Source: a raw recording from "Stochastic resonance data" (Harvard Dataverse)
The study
The authors patch-clamp isolated rabbit sinoatrial node (heart pacemaker) cells in perforated-patch current clamp, inject sine waves or noise of different amplitudes, and image calcium, to examine the role of stochastic resonance (an effect in which added noise can help a system respond to weak signals).

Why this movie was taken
It is one trial at a listed noise amplitude of 25 pA. Top: calcium indicator fluorescence (dye not recorded), grey, fixed contrast. Bottom: the same field as smoothed dF/F, black 0 to white 0.27; relative values only, with each pixel's slowly varying 25th percentile as baseline. 500 frames of 40 ms cover the whole 20 s; each averages 16 camera frames (400 per second, inferred) and is binned 2x2, so faster events are blurred. No current is injected at 0-10 s (frames 1-250), the cell's own baseline; white noise is injected through the patch pipette at 10-20 s (frames 251-500), timing taken from the protocol and consistent with the voltage trace. No drug is listed; voltage is not shown; pixel size is unknown. Movement or focus shifts also appear in dF/F. Other cells or debris may be in view; straight horizontal steps or fine grids are probably camera artefacts. Brightness is not comparable between movies.

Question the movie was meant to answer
Does the cell's calcium activity differ between the period without injected current and the period with noise, and if so, how?

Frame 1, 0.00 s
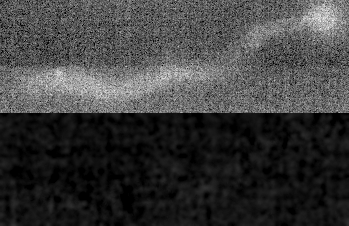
An isolated rabbit sinoatrial node cell, long, thin and sinuous, lies across the field, its indicator-loaded cytoplasm fading in and out along its length. The rounder, brighter body at its far end could be a thicker part of the same cell, or a neighbour or debris. In such cells, pacemaking is known to couple two oscillators. Ryanodine receptors on the sarcoplasmic reticulum give local calcium releases during diastole, and sodium-calcium exchange turns that calcium into inward current, which joins the funny current and calcium-channel currents to bring the membrane to threshold. The action potential then opens L-type channels, triggers a cell-wide calcium transient, and SERCA refills the store. A cell whose releases are too weak or disordered may stay below threshold; the experiment asks whether noise current, through the patch pipette, changes its calcium activity, perhaps by lifting subthreshold fluctuations to threshold.

No current is being injected yet. The cell shows neither a transient nor a resolvable local release: dF/F is low and mottled alike over cell and background, as expected of detector noise. Resting fluorescence marks where dye sits and cell thickness as much as calcium. One 40 ms frame cannot tell a dormant cell from one caught between beats.

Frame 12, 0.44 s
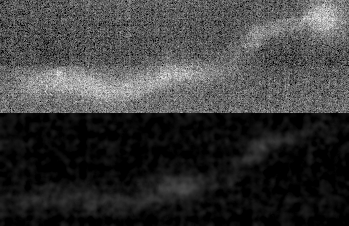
The cell is not dormant: with no current injected it fires a cell-wide calcium transient, so the first frame caught it at rest between events. dF/F rises faintly along the cell at 0.24 s, is strong along almost its whole length by 0.28 s and peaks at 0.32 s. That near-simultaneity over one 40 ms frame favours an action potential opening L-type channels and triggering ryanodine receptors everywhere, rather than a slow propagating calcium wave; without voltage this is an inference.

Release is uneven. The mid-cell and the bend toward the far end are still brightest at 0.36 s, while the thin stretch between them, which rose least, has dimmed, perhaps because the brighter regions hold more store or clear calcium later. These same two regions lit first, mid-cell at 0.04 s and the bend at 0.08 s, weakly but above anything in the background, so they are probably local ryanodine-receptor releases late in diastole. The cell has nearly returned to baseline by 0.44 s, consistent with SERCA and sodium-calcium exchange removing calcium. The rounder end body responds only weakly.

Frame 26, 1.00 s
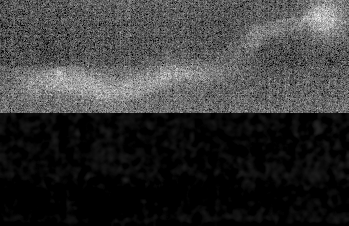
The cell finishes clearing its first transient and then stays in diastole without another beat. By 0.52 s only a trace of signal remains at the bend toward the far end, and by 0.64 s dF/F along the cell matches background. Removal thus takes roughly a quarter of a second, consistent with SERCA refilling the store and sodium-calcium exchange extruding the rest. The bend clearing last fits its late brightness earlier.

No second transient follows within about 0.7 s of the first upstroke. Isolated rabbit node cells near body temperature often cycle in under half a second, so this cell is probably slow or irregular, though one interval cannot tell which. Faint patches appear on the cell between its near end and mid-cell at 0.80 s, and toward the end body at 0.92 s. They may be weak diastolic releases that failed to recruit a beat, but barely exceed noise. At 1.00 s the lower field darkens, background included, so this is a camera offset, not falling calcium.

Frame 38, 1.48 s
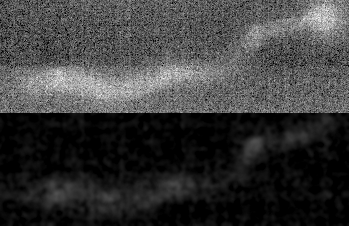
The cell leaves diastole and starts a second cell-wide calcium rise, still with no current injected. It is silent through 1.24 s. Then dF/F rises faintly in the thick stretch near its near end at 1.32-1.36 s, and by 1.40 s also further along toward mid-cell, with hints at the bend and beyond. This activity lasts through 1.44 s, spreading rather than strengthening, since the first patch ebbs as its neighbours light. That makes it a better candidate for late-diastolic ryanodine-receptor release than the earlier flickers. Through sodium-calcium exchange, such release could help carry the membrane to threshold, though the order alone does not prove that it does.

By 1.48 s nearly the whole cell is raised, with the thick stretch and bend strongest. Distant segments rise together, favouring an action potential over a wave creeping from the near end, though slow multi-site release without a spike remains possible. The signal is still weak, probably caught early in the upstroke. About 1.2 s separates the two onsets, which supports slow spontaneous pacing; regularity needs more beats.

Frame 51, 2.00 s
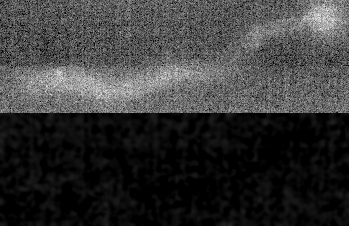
The second rise becomes a full beat: calcium is already strong along the whole cell at 1.52 s and peaks at 1.56 s, after a faint foot lasting about 0.15 s. That weak foot followed by an abrupt, near-synchronous jump fits an action potential opening L-type channels and recruiting ryanodine receptors everywhere, and makes slow multi-site release without a spike unlikely. The rounder end body again barely responds, so it is less likely to be an active part of this cell.

Removal is fast at first: dF/F has fallen steeply by 1.64 s, lingering most at mid-cell. The last remnant, from 1.76 s, lies between the thick stretch and mid-cell, and the cell is near background by 1.92-2.00 s. SERCA and sodium-calcium exchange are probably responsible, perhaps less effective in that segment. The bend does not clear last this time, so its lateness in the first beat was not a fixed property. A small mid-cell spot at 1.84 s appears after that region had reached background at 1.80 s, so it is more likely a weak local release than residual calcium. The cell is back in quiet diastole.

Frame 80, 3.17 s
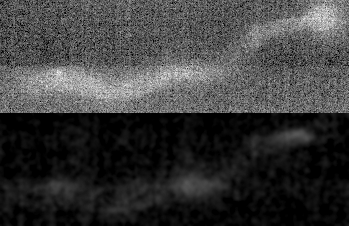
The cell goes through a longer diastole with local calcium release, then begins a third cell-wide event, still without injected current. At 2.20 s a compact patch lights up in the thick stretch near the near end, clear of the background while most of the cell stays dark, and it is gone by 2.40 s. The same region releases again at 2.69 s as a smaller, sharper spot. Both lie where the second beat's foot appeared, but no cell-wide rise follows either, perhaps because the store or membrane had not recovered enough. The cell is quiet at 2.97 s.

From 3.05 s a patch lights at mid-cell, strengthens over three frames and shifts slightly toward the bend, as if neighbouring ryanodine-receptor clusters were recruited in turn. By 3.17 s calcium is modestly raised along much of the cell, most there and, separately, between the bend and the end body. A build-up from quiet rules out a decay. Sodium-calcium exchange driven by this release could be helping the membrane toward threshold. If it becomes a beat, the interval has lengthened from about 1.2 to roughly 1.7 s, suggesting slow, irregular pacing.

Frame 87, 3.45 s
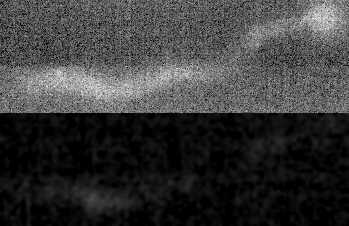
The cell completes a third spontaneous beat, so the modest rise at 3.17 s was its foot, not release without a spike. At that point calcium was patchy, strongest at mid-cell and short of the end body. By 3.21 s it is raised along the whole cell, and at 3.25 s it is high everywhere, most in the thick stretch and at the bend. The patches do not match the peak pattern, which favours late-diastolic ryanodine-receptor release at several sites, then an action potential recruiting the rest through L-type channels. These sites differ from the second beat's foot, so the cell probably has no fixed release leader.

Calcium stays high at 3.29 s, falls steeply by 3.37 s and is nearly gone by 3.45 s, consistent with SERCA and sodium-calcium exchange. A faint remnant persists between the thick stretch and mid-cell. At the peak, a narrow band crosses the end body without its round outline lighting up, suggesting the cell runs past a separate object. Upstroke intervals of about 1.2 and 1.7 s support slow, irregular pacing before noise.

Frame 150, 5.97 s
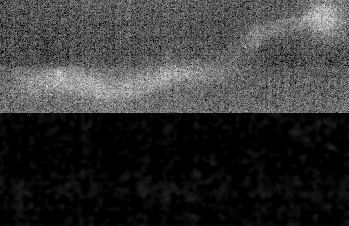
The cell stops beating and rests in a long diastole broken by local calcium releases, still with no injected current. The third beat's remnant between the thick stretch and mid-cell fades by about 3.7 s, and a faint, diffuse patch sits at mid-cell at 3.85 s. Further weak signal at 4.1-4.3 s spreads over several segments.

The main event is at 4.57 s: a compact, bright release at mid-cell, lasting about 0.12 s, while the rest of the cell stays dark. It is probably a group of ryanodine-receptor clusters firing from a reloaded store. Mid-cell led the previous beat, yet this stronger release recruits nothing, and a weaker one follows there at 4.89-4.93 s. Single spots then appear in the thick stretch at 5.25 s, between the bend and the end body at 5.53 s, and in the thick stretch again at 5.65 s. By 5.97 s the cell is quiet.

The store therefore keeps releasing calcium while no cell-wide transient occurs for more than 2.5 s. Sodium-calcium exchange current from one or a few sites may be too small to reach threshold, or the membrane may have become less excitable.

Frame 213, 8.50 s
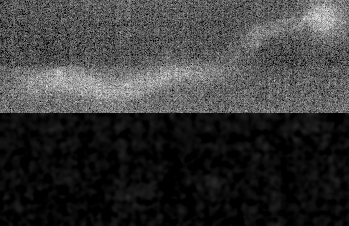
The cell stays silent as a pacemaker without injected current, but its store goes on releasing calcium locally. Mid-cell is the most active site, with a compact release at 6.49 s, another at 7.01-7.09 s and a third at 8.14-8.22 s, each gone within a few frames. The event at 7.01 s also has weak signal along much of the cell, so several ryanodine-receptor sites probably fired close together.

At 7.66 s a broad patch lights the thick stretch and an elongated one lies between the bend and the end body, with weaker signal toward mid-cell shortly before. The separation argues for independent release sites rather than one wave. Weaker spots at mid-cell and beyond the bend at 8.10 s precede the larger mid-cell release, and by 8.50 s the cell is near background.

None of these events grows into a full transient, so the 7.66 s pattern is failed recruitment rather than the edge of a beat. The pause since the third beat now exceeds 5 s. The calcium clock is still running, but its releases stay too small, too few or too poorly synchronised to ignite the membrane.

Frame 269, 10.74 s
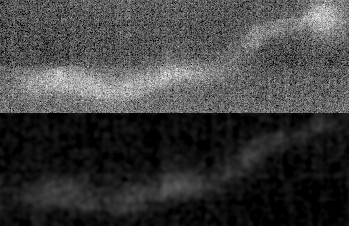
The cell ends a pause of about 7.5 s with a cell-wide calcium rise under injected current. Before the noise, its releases become broader without igniting a beat. From 8.90 s a mid-cell patch is joined by the thick stretch and the segment between them, and at 9.06-9.10 s most of the near half is weakly raised before fading. One small spot follows beyond mid-cell toward the bend at 9.26 s. At 9.98 s, just before the protocol switch, calcium is weakly raised from the thick stretch to the bend and then fades. It starts too early to be a response to noise and is multi-site release that failed to recruit a beat.

After the switch a patch lights the thick stretch at 10.46 s, with weak signal beyond the bend, and a faint broader rise appears at 10.62-10.66 s. At 10.74 s calcium is raised along nearly the whole cell, most at mid-cell, and into the narrow band across the end body. That extent, coming straight after near-quiet, favours an action potential's early rise. Noise current may have helped reach threshold, but the cell beat spontaneously before, so one event cannot show it.

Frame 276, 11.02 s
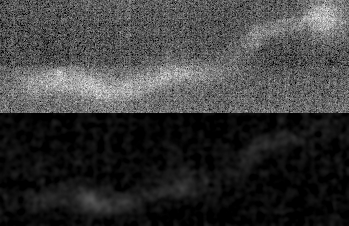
The cell fires a full beat about 0.8 s into the noise, so the modest rise at 10.74 s was an early rise. Calcium jumps along almost the whole cell within the next 40 ms and is higher still at 10.82 s. This favours an action potential opening L-type channels and triggering ryanodine receptors nearly synchronously. The transient is the largest so far, even though about a quarter of the cell reaches the display ceiling and is therefore underestimated. A likely reason is that the store had 7.5 s without a beat in which to load, although noise cannot be excluded.

Removal is quick: dF/F has fallen clearly by 10.90 s and is faint along the cell by 10.98 s. The decay time constant, roughly 50-60 ms, resembles the beats before noise, giving no sign that the current alters SERCA or sodium-calcium exchange clearance. At 11.02 s the segment between the thick stretch and mid-cell still holds signal while its neighbours fade. It declines smoothly, so slow clearance is likelier than a cluster releasing again. Whether noise triggered this beat remains open.

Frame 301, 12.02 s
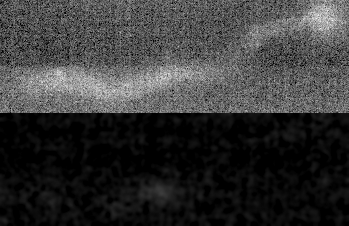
The cell clears its first beat under noise, rests in diastole, and then begins local calcium release again. The signal between the thick stretch and mid-cell fades steadily to a diffuse remnant by 11.18 s and is almost gone by 11.34 s. A smooth decline with no second rise favours slow clearance there over extra release.

From 11.34 to 11.98 s the cell stays near background, apart from a faint patch near the end body at 11.54 s that barely exceeds noise, and no beat occurs. Ongoing noise current thus does not drive continuous firing, probably because the membrane and store must recover first.

At 12.02 s a compact patch appears at mid-cell, probably ryanodine-receptor release from a refilled store. It comes about 1.3 s after the last upstroke, close to the shorter spontaneous interval seen early on, and could be an isolated release or another beat's foot.

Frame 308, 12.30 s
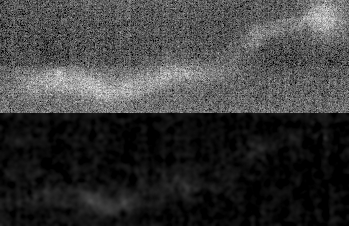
The cell fires its second beat under noise, so the mid-cell patch at 12.02 s was followed by full recruitment, unlike many of the isolated releases before noise. By 12.06 s calcium is modestly raised along the whole cell, no further ahead at the patch than in the thick stretch, and by 12.10 s it is high everywhere, peaking in the thick stretch and near mid-cell. This fits an action potential opening L-type channels rather than a wave spreading from the patch. Sodium-calcium exchange driven by that release may have helped reach threshold, as may the noise current.

Calcium is falling by 12.18 s and mostly cleared by 12.26 s, about as fast as before noise. A remnant lingers between the thick stretch and mid-cell at 12.30 s; its recurrence there favours slow local removal over chance re-release. The interval of about 1.3 s lies within the range of the early spontaneous beats, though it follows a pause of 7.5 s, so the cell has resumed its earlier pace rather than exceeded it.

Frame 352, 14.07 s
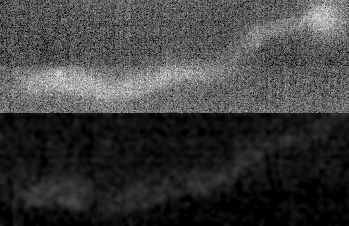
The cell clears its second beat under noise, rests for over a second with a few local releases, then begins another cell-wide calcium rise. The remnant between the thick stretch and mid-cell is gone by 12.59 s, consistent with slow local removal. At 13.07-13.15 s weak signal appears at mid-cell and in the slow-clearing segment. At 13.35 s a compact spot lights between the bend and the end body, with a fainter one at mid-cell. These are probably ryanodine-receptor releases, and none recruits a beat. The faint near-end patches at 12.91, 13.19 and 13.79 s barely exceed noise.

At 14.07 s calcium is modestly raised from the thick stretch, where it is strongest, through mid-cell and the bend toward the end body. The region that cleared last in several earlier beats is comparatively dim, which favours an early rise over decay. Release has probably begun at many sites, or an action potential is just opening L-type channels; a peak is not yet shown.

If this is a beat, its interval is about 2.0 s, with none between, so continuous noise is not obviously speeding the cell beyond its early pace.

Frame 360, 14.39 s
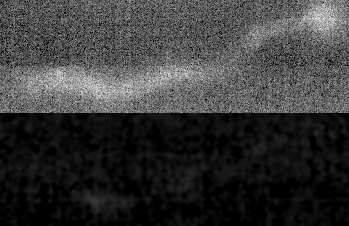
The cell fires its third beat under noise, so the modest rise at 14.07 s was an early upstroke. Calcium is raised along the whole cell within 40 ms, and the thick stretch no longer leads. This again favours an action potential opening L-type channels and triggering ryanodine receptors throughout, rather than a wave from that end. By 14.19 s mid-cell is highest, with the thick stretch and bend also strong, suggesting regional differences in store content or release-site density.

Calcium falls clearly by 14.23 s and is near background by 14.35 s, so SERCA and sodium-calcium exchange probably clear it about as fast as before. Mid-cell stays highest early in the decay, but the last trace, at 14.39 s, lies between the thick stretch and mid-cell, supporting slow local removal there.

The onset interval is 2.0 s, following one of 1.3 s. Pacing under noise thus remains slow and irregular, with no sign yet of entrainment or of a pace faster than the early spontaneous beats.

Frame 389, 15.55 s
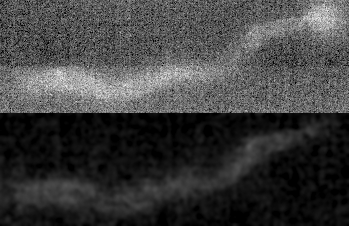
The cell rests for about a second under continuing noise, makes one broad but failed release, then begins another cell-wide calcium rise. The remnant between the thick stretch and mid-cell has largely gone by 14.59 s. At 15.07-15.11 s the thick stretch and mid-cell light together, with weaker signal along the rest of the cell, and all of it fades by 15.15 s. This is probably near-simultaneous ryanodine-receptor release at several sites, too weak to trigger a beat. The faint patches at 15.35 s in the thick stretch and near the bend barely exceed noise.

A weak foot follows at 15.51 s, slightly stronger in the thick stretch. By 15.55 s calcium is modestly raised along the whole cell and into the narrow band across the end body. That nearly even rise favours an action potential just opening L-type channels over a wave from one site. The slow-clearing region is not brightest, which argues for an early rise rather than decay, though the peak is not yet shown.

If this is a fourth beat, its interval is about 1.5 s, after 1.3 and 2.0 s. Those values overlap the early spontaneous ones.

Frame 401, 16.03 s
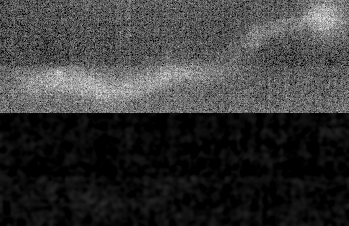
The cell completes its fourth beat under noise, so the even rise at 15.55 s was an early upstroke. By 15.63 s calcium is high along the whole cell at once, again favouring an action potential opening L-type channels and triggering ryanodine receptors throughout. The thick stretch, mid-cell and bend reach the display ceiling, while the segment between the thick stretch and mid-cell rises less.

Removal is fast: dF/F has dropped steeply by 15.71 s and is near background by 15.95 s, probably through SERCA and sodium-calcium exchange. The weaker segment is again the last to clear, faintly visible at 15.87 s. A larger load therefore does not explain its slowness; sparser local pumps, or calcium diffusing in from its neighbours, might, although slight cell movement could contribute.

The onset interval is about 1.5 s, after 1.3 and 2.0 s. Full transients thus recur at slow, uneven intervals under noise, without clear acceleration.

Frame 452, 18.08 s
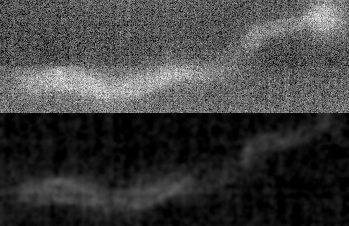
The cell rests under continuing noise, makes two failed releases, and then begins another cell-wide rise. A faint spot at 16.35 s in the slow-clearing segment barely exceeds noise. At 16.47-16.55 s weak signal passes through the thick stretch, mid-cell and bend and is gone by 16.59 s. The cell is quiet at 16.71 and 17.07 s.

At 17.27-17.39 s it produces its strongest event short of a beat so far. The thick stretch lights brightly, and weaker signal appears at mid-cell and between the bend and the end body almost at once. The thick stretch fades first, leaving diffuse patches near mid-cell at 17.39 s and a brief glow at the bend until 17.47 s. Ryanodine-receptor release has probably spread over many sites, perhaps with a small subthreshold depolarisation, yet it reaches only about a seventh of a full transient. Even with noise current, the membrane evidently stayed below threshold.

By 18.08 s calcium is modestly raised from the thick stretch to the end body, favouring an early action-potential upstroke. No beat came between, so this interval is about 2.5 s, the longest under noise, and noise shows no sustained acceleration.

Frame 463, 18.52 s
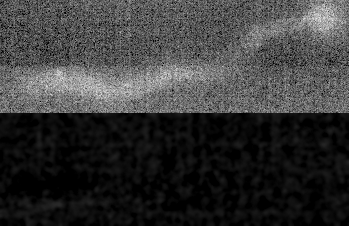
The cell fires its fifth observed beat under noise, so the modest rise at 18.08 s was an early upstroke. By 18.16 s calcium is high along its whole length at once, again favouring an action potential that opens L-type channels and recruits ryanodine receptors throughout. The thick stretch, mid-cell and bend reach the display ceiling. The segment between the thick stretch and mid-cell rises less, as in the previous beat, so these regional differences probably reflect local store content, release-site density or geometry.

Removal is again fast: dF/F has dropped steeply by 18.24 s and is near background by 18.44 s, probably through SERCA and sodium-calcium exchange. That weaker segment holds the last clear trace at 18.36 s, supporting a persistent local difference in clearance. No convincing local release follows by 18.52 s. Full beats under noise look and clear much like spontaneous ones; any noise effect would more likely lie in when beats start, and their timing remains irregular.

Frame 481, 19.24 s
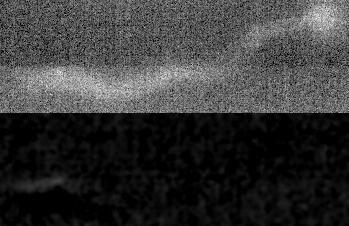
The cell releases calcium at several sites about 1 s after its fifth upstroke under noise, but this does not grow into a beat. The signal builds from 19.04 s and is greatest at 19.08-19.12 s, when patches stand out between the thick stretch and mid-cell, at mid-cell, at the bend and near the end body, with gaps between them. All have faded by 19.24 s, including the patch in the usually slow-clearing segment. Cell-wide calcium reaches only about a seventh of a full transient at any moment, so this is not the tail of a beat. Ryanodine receptors may fire before the store or membrane has recovered enough, so even with noise current, sodium-calcium exchange may not reach threshold.

The thick stretch behaves differently: from 19.00 s only one margin brightens while the opposite side becomes unusually dark, and this persists at 19.24 s. Raw fluorescence shows the same paired gain and loss, which a small sideways shift of the cell explains better than release. The patches at mid-cell and the bend lack such a dark partner and are more likely real calcium release.

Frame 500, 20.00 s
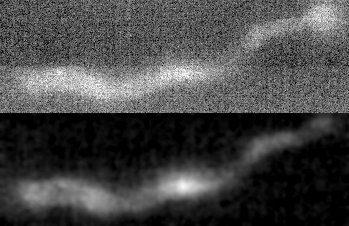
The cell ends the recording with its sixth beat under noise. It is quiet by 19.64 s. At 19.72-19.76 s a patch appears at mid-cell with a fainter one in the thick stretch, probably ryanodine-receptor release, but calcium returns to background at 19.80-19.84 s, so this release does not run directly into the beat. A new foot appears at 19.88 s, with a compact thick-stretch spot and weak signal along the whole cell, and sodium-calcium exchange may then help bring the membrane to threshold alongside the noise current.

Calcium is high everywhere at 19.96 s, the peak, as expected of an action potential recruiting L-type channels. By 20.00 s it is already falling, still highest at mid-cell and lowest at the bend and beyond. The slow-clearing segment rose strongly this time; the dip lies beside it, toward mid-cell. The margin signal in the thick stretch has gone by 19.48 s, fitting a brief cell shift.

Noise intervals of 1.3, 2.0, 1.5, 2.5 and 1.8 s remain uneven. Beats resemble spontaneous ones in spread and clearance. Six occur during noise against three before it, but one trial cannot show that the current is the cause.

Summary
This sinoatrial node cell alternates quiet diastole, weak local calcium release and abrupt cell-wide transients. The likely sequence is that ryanodine receptors release stored calcium, sodium-calcium exchange helps depolarise the membrane, and an action potential opens L-type channels and recruits release throughout. SERCA and sodium-calcium exchange then probably restore resting calcium. Voltage is not shown, so this chain is inferred from known physiology (PMC3695077).

Without current, the cell beat at about 0.27, 1.5 and 3.2 s, then stopped for 7.5 s. The store stayed active in the pause: a bright mid-cell release came at 4.57 s, others at 6.49, 7.05, 7.66 and 8.18 s, and a broader one at 9.06 s, all failing to recruit a beat.

Under noise, beats began at about 10.8, 12.1, 14.1, 15.6, 18.1 and 19.9 s. The first was the largest of all, probably because the store had loaded through the pause. Calcium rose nearly synchronously along the cell and mostly cleared within 0.2 s, apart from a remnant. Multi-site release still failed at times, notably at 15.11, 17.31 and 19.08 s.

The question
Yes, activity differs, mainly in when beats occur. Three beats fell before noise, all in the first 3.3 s, and six during it, spread to the end. No full transient occurs in any frame between about 3.5 and 10.7 s, so firing resumed about 0.8 s after noise began.

Other features do not clearly differ. Decay time constants are about 43-54 ms before and 48-57 ms during noise. Noise intervals, 1.3 to 2.5 s, are no shorter than the early 1.2 and 1.7 s. Local releases were about as frequent, roughly 2.6 per second of diastole before and 1.9 during. Noise therefore coincided with renewed, sustained firing rather than faster or different beats.

Cause is not shown. Three against six beats in one trial is compatible with chance, and this trial has no later period without current. In four other recordings at 25-50 pA beats were also more numerous during noise than before it (0 to 1, 0 to 17, 2 to 4 and 7 to 14). However, one of those cells kept firing after noise stopped, and another ended a similar pause of over 7 s before noise began. Stochastic resonance cannot be concluded from this movie alone.

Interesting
First, the segment between the thick stretch and mid-cell usually clears last (11.02 s), although on average it rises less than its neighbours. Its signal declines smoothly, which favours slow removal over new release. It may have sparse SERCA or exchanger, or receive calcium by diffusion. I am confident of the pattern, less of the cause, since the cell shifts slightly during beats. Fast ratiometric imaging, then SERCA and exchanger staining of the same cell, would test it.

Second, the early rise changes place: at mid-cell from 3.05 s, strengthening and shifting toward the bend before the beat, but nearly even at 15.55 s. Leading release sites may vary from beat to beat. Confidence is moderate, because 40 ms frames blur onset. Full-rate imaging aligned to voltage, with ryanodine-receptor block, would test it.

Third, release often fails to recruit a beat, whether strong at one site (4.57 s) or weaker at many (17.31 s). Size of release alone therefore does not decide success; membrane excitability, synchrony or store load may. In guinea-pig node cells that do not fire, releases are small and disorganised and the membrane is depolarised (PMC8063038). Confidence is high for failure, low for mechanism. Simultaneous voltage, caffeine-estimated store load and beta-adrenergic stimulation could separate these.

